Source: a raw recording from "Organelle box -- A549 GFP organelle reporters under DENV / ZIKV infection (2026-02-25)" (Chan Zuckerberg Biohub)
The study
Live A549 human lung adenocarcinoma cells, each well carrying one GFP-tagged organelle marker, were imaged in 3D every 6 h on a spinning-disk confocal in two uninfected wells, one Dengue-virus well and one Zika-virus well. The collection allows organelle and cell appearance to be compared across conditions; nobody chose this field for what it shows, and it may be uneventful.

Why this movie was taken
It is one uninfected control field, from well B3. Left panel: GFP-tagged NCLN, a marker for endoplasmic reticulum, as the archive's maximum projection, which may not span the cells' whole depth; gamma 0.7, brightest parts can saturate. Right panel: label-free phase of the same field, one plane. No channel marks nuclei, membranes or infection. There are only 4 frames, at 0, 6, 12 and 18 h after the first, so cells can move, divide or detach unseen between frames. Scale 0.352 µm per pixel (each panel about 210 µm wide). Contrast is fixed across the movies of this marker; bleaching, drift and focus are not corrected. Fields of one well may overlap and are not independent replicates.

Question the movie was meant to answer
Without virus, what do the distribution and brightness of the NCLN signal, and the shape, number and arrangement of the cells, look like over 18 h, and does any of it change?

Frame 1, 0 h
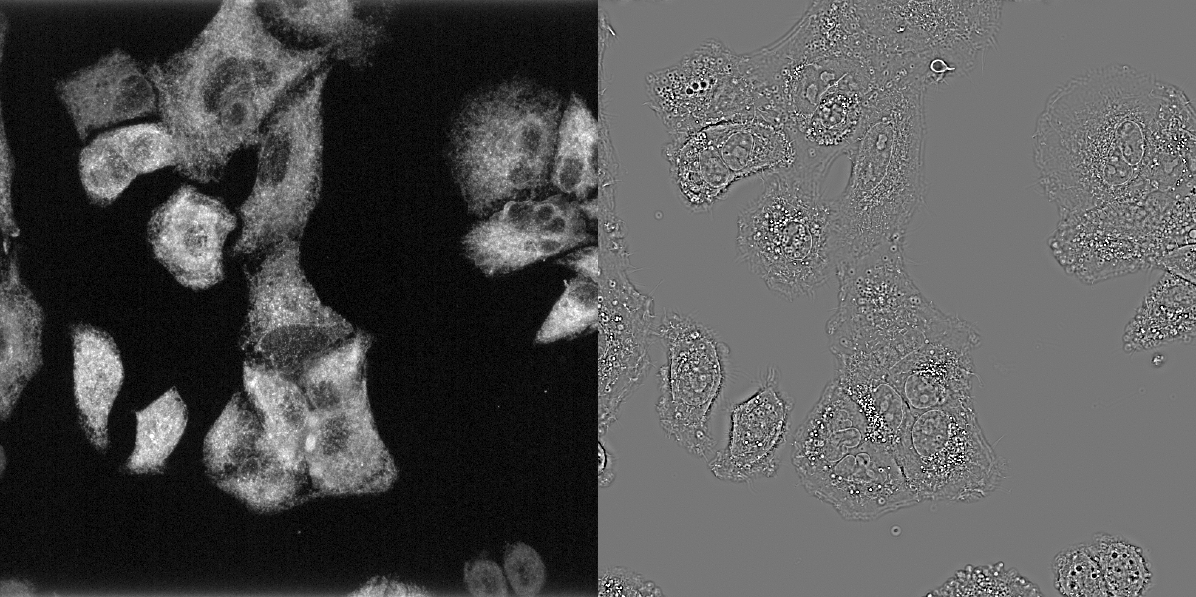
These are A549 cells, a lung adenocarcinoma line that grows as a loosely cohesive epithelium, filmed here without virus. Nicalin (NCLN) is an ER membrane protein. Other work places it with NOMO and TMEM147 in a complex that joins the Sec61 translocon while ribosomes insert multi-pass membrane proteins, so its signal should follow the ER sheets and tubules. Dengue and Zika viruses translate their polyprotein at the ER and remodel its membranes into replication sites. This control shows how much the ER and the cells vary on their own over 18 h.

At the start the cells are subconfluent, joined into chains and islands with a few solitary cells and much open substrate. Most are flat and attached, and phase shows nuclei with nucleoli and many cytoplasmic granules, perhaps lipid droplets or other vesicles. NCLN fills the cytoplasm, usually densest around dimmer nuclei, and thins into a lacy mesh at spread margins, as expected of an ER network. In the two compact, spindle- to wedge-shaped solitary cells it looks nearly uniform, probably because thicker cytoplasm projects ER over the nucleus. Signal differs severalfold between neighbours, which could reflect expression, cell thickness or both. A dim, closely paired couple near the lower edge might be recent daughters, but no division is visible.

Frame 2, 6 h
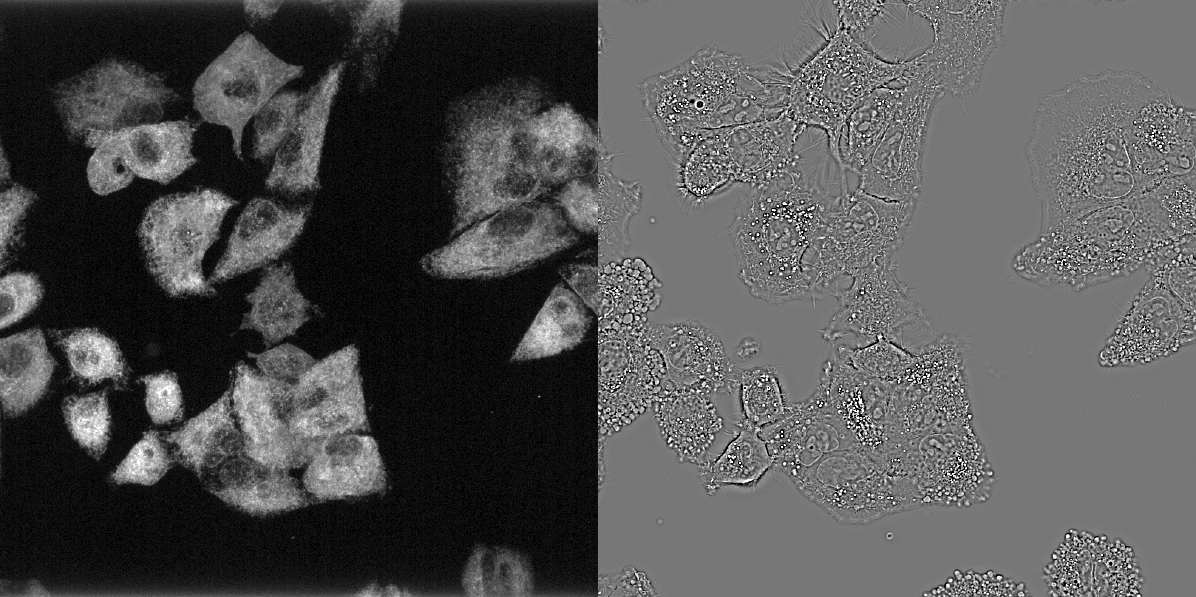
The cells are proliferating and rearranging while their ER stays well distributed. Where two solitary cells stood, there are now four smaller ones in two close pairs, so both probably divided in the unseen interval; cells migrating in could also contribute. Each pair carries about as much total NCLN signal as the single cell it replaced, or up to a fifth more, as expected if each daughter inherited a share of the ER. Their earlier compact shape may therefore partly reflect approaching division. All four are bright in NCLN, and most show a dimmer nucleus within a ragged peripheral ER mesh. In the upper group, a bright body that held two adjacent nuclei now appears as two bodies, perhaps another pair of daughters separating.

The upper chain has loosened into more compact, angular cells. Fine fibres radiate from one of them in phase, probably retraction fibres left as a spread margin pulled back. Either mitotic rounding or loss of adhesion in interphase can leave them (PMC10165398). Thin contacts persist in phase across several gaps in the NCLN signal, so some of those gaps are ER-poor margins rather than full separations.

The dim lower couple remains together. Coarse beads, present at 0 h on the lower-edge and right-island cells, now also edge the couple, the left-edge cells and a corner cell of the lower island. Nuclei in the corner cell stay sharp, so blebs or vesicles fit better than a focus change. NCLN shows no brightness shift or field-wide ER collapse.

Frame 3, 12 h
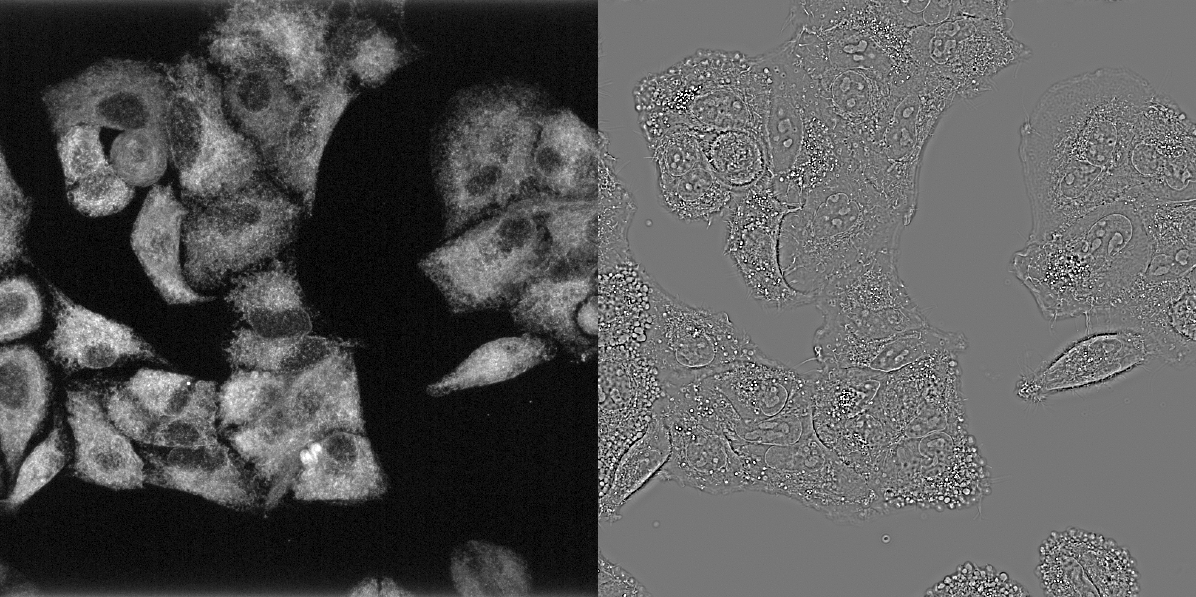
The cells are respreading and closing gaps, so the loosened state at 6 h was temporary. NCLN-positive cytoplasm now covers about 46% of the field, up from 34%. The upper chain is a broader, flatter sheet, and its conspicuous fibres are gone, probably covered or lost as margins readvanced. The four small cells can no longer be matched with certainty, but larger cells with clear nuclei occupy their area and abut the lower island, as expected if the probable daughters spread and rejoined neighbours.

In these flatter cells NCLN forms a fine mesh, and a thin rim outlines several nuclei, consistent with ER membrane continuous with the nuclear envelope.

Not every cell is spreading. One in the upper group is round with nearly even NCLN, perhaps mitotic or loosely attached. A compact spindle now lies beside the right island. It may be the wedge-shaped cell seen there before, but a flat cell fills the wedge's former place, so its identity is open. A second compact spindle lies at the left edge.

A cluster of very bright NCLN blobs sits beside the nucleus of the corner cell in the lower island. A weaker bright patch lay in about the same place at 0 and 6 h, and phase shows no matching fragments, so an ER-rich inclusion now fits better than debris of a dying cell. The surrounding ER looks intact.

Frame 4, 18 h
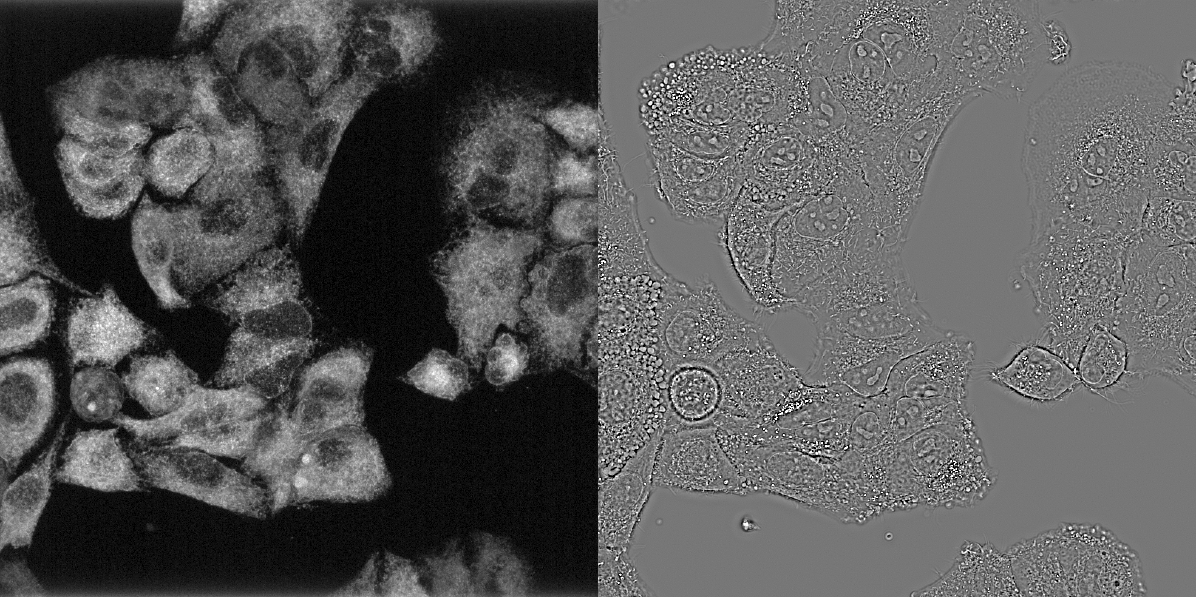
The cells probably keep dividing and remodelling their contacts while their ER stays intact; NCLN-positive cytoplasm now covers about half the field. The compact spindle beside the right island is gone, and two small cells stand there, joined by a thin link in phase. They are probably its daughters, although mitosis itself was missed. One already tapers along the substrate; the other is rounder, with a bright NCLN rim and patches. Compaction does not reliably announce division, though. Where the left-edge spindle lay, a single longer cell with a clear nucleus is seen, and a crescent-shaped compact cell in the upper group remains single.

The round cell in the upper group is gone. A polygonal cell with ER around a dim nucleus lies about 15 µm from its place, and its bright neighbours now show three nuclei instead of two. The round cell may have respread, or divided and contributed to both changes. Either favours transient rounding, perhaps mitotic, over death. A new round cell sits in the lower island, sharply bounded in phase and dimmer in NCLN, with one bright spot. It could be mitotic, loosely attached or dying.

The bright blobs on the lower island persist at about half their former area, without ER collapse in their neighbours. Across 18 h, rounding, compaction and uneven NCLN occur without virus, so none alone would indicate infection.

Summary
These uninfected A549 cells grow as a loosely cohesive epithelium, in which each cell changes its spread area and contacts while keeping an ER that fills its cytoplasm. NCLN, an ER membrane protein tied in other work to multi-pass protein insertion at the translocon (PMC7505659), follows that network. At 0 h, flat cells formed chains and islands, with a few compact solitary cells. By 6 h, four small, NCLN-bright cells stood where two solitary ones had been, probably daughters, since each pair carried about the total signal of the cell it replaced. The upper chain had loosened, leaving probable retraction fibres. By 12 h, its cells had respread into a broad sheet, and enlarged cells had joined the lower island, while one upper cell was round and compact spindles lay beside the right island and at the left edge. By 18 h, two small linked cells occupied the right spindle's place, probably its daughters, but only one spread cell was seen in the left one's place. The upper round cell had respread or divided, and a new one had appeared in the lower island. Mitosis itself was never caught.

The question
The movie answers this partly. In all four frames, NCLN stays cytoplasmic and reticular, usually dense around dimmer nuclei and sparse at spread margins, with no field-wide collapse. NCLN-positive cytoplasm covers 36, 34, 46 and 52% of the field at 0, 6, 12 and 18 h. Mean signal per covered area falls about 13% by 18 h, nearly all of it after 6 h, while total signal rises by about a quarter. Three other uninfected fields also gained area and total signal, and lost 5 to 7% per area. Cells growing, spreading and entering the field could explain this; bleaching or focus may contribute to the dimming. Neighbours differ severalfold. Cell arrangement does change: contacts loosen at 6 h and the sheet re-forms at 12 h. Cell number appears to rise, best supported by 0 to 6 h and 12 to 18 h, but migration could contribute. One field, 6 h gaps and no nuclear or membrane marker prevent division rates, reliable lineages or variation between wells from being measured.

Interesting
1. Bright NCLN material sits beside the nucleus of the lower island's corner cell in all four frames, weaker at 0 and 6 h and brightest and most clustered at 12 h. It could be stacked ER membranes, or blebs or debris, though phase shows no matching fragments. Overexpressed ER proteins can induce stacks in other cells, and tagged calnexin does so even with a monomeric tag (PMC2737311), so changing the tag alone would not settle it. Low confidence; electron microscopy and an untagged ER marker would test this.

2. The round cells at 12 and 18 h are about a quarter to a third dimmer than bright neighbours, though close to the field average. Rounding may spread or reorganise the ER, or these cells may express less NCLN or rise above the imaged planes. The cause is uncertain; full-depth stacks with DNA and viability dyes would separate these.

3. Coarse phase beads come and go cell by cell. They edge a lower-edge cell from 0 to 12 h, then that margin flattens by 18 h. They appear by 6 h on the left-edge group and the lower island's corner cell, and by 12 h on one upper cell, while other margins stay smooth. They could be blebs, vacuoles or lipid droplets, marking a reversible cell state. Moderate confidence that they are real structures, low on identity; lipid and membrane dyes with faster imaging would tell.

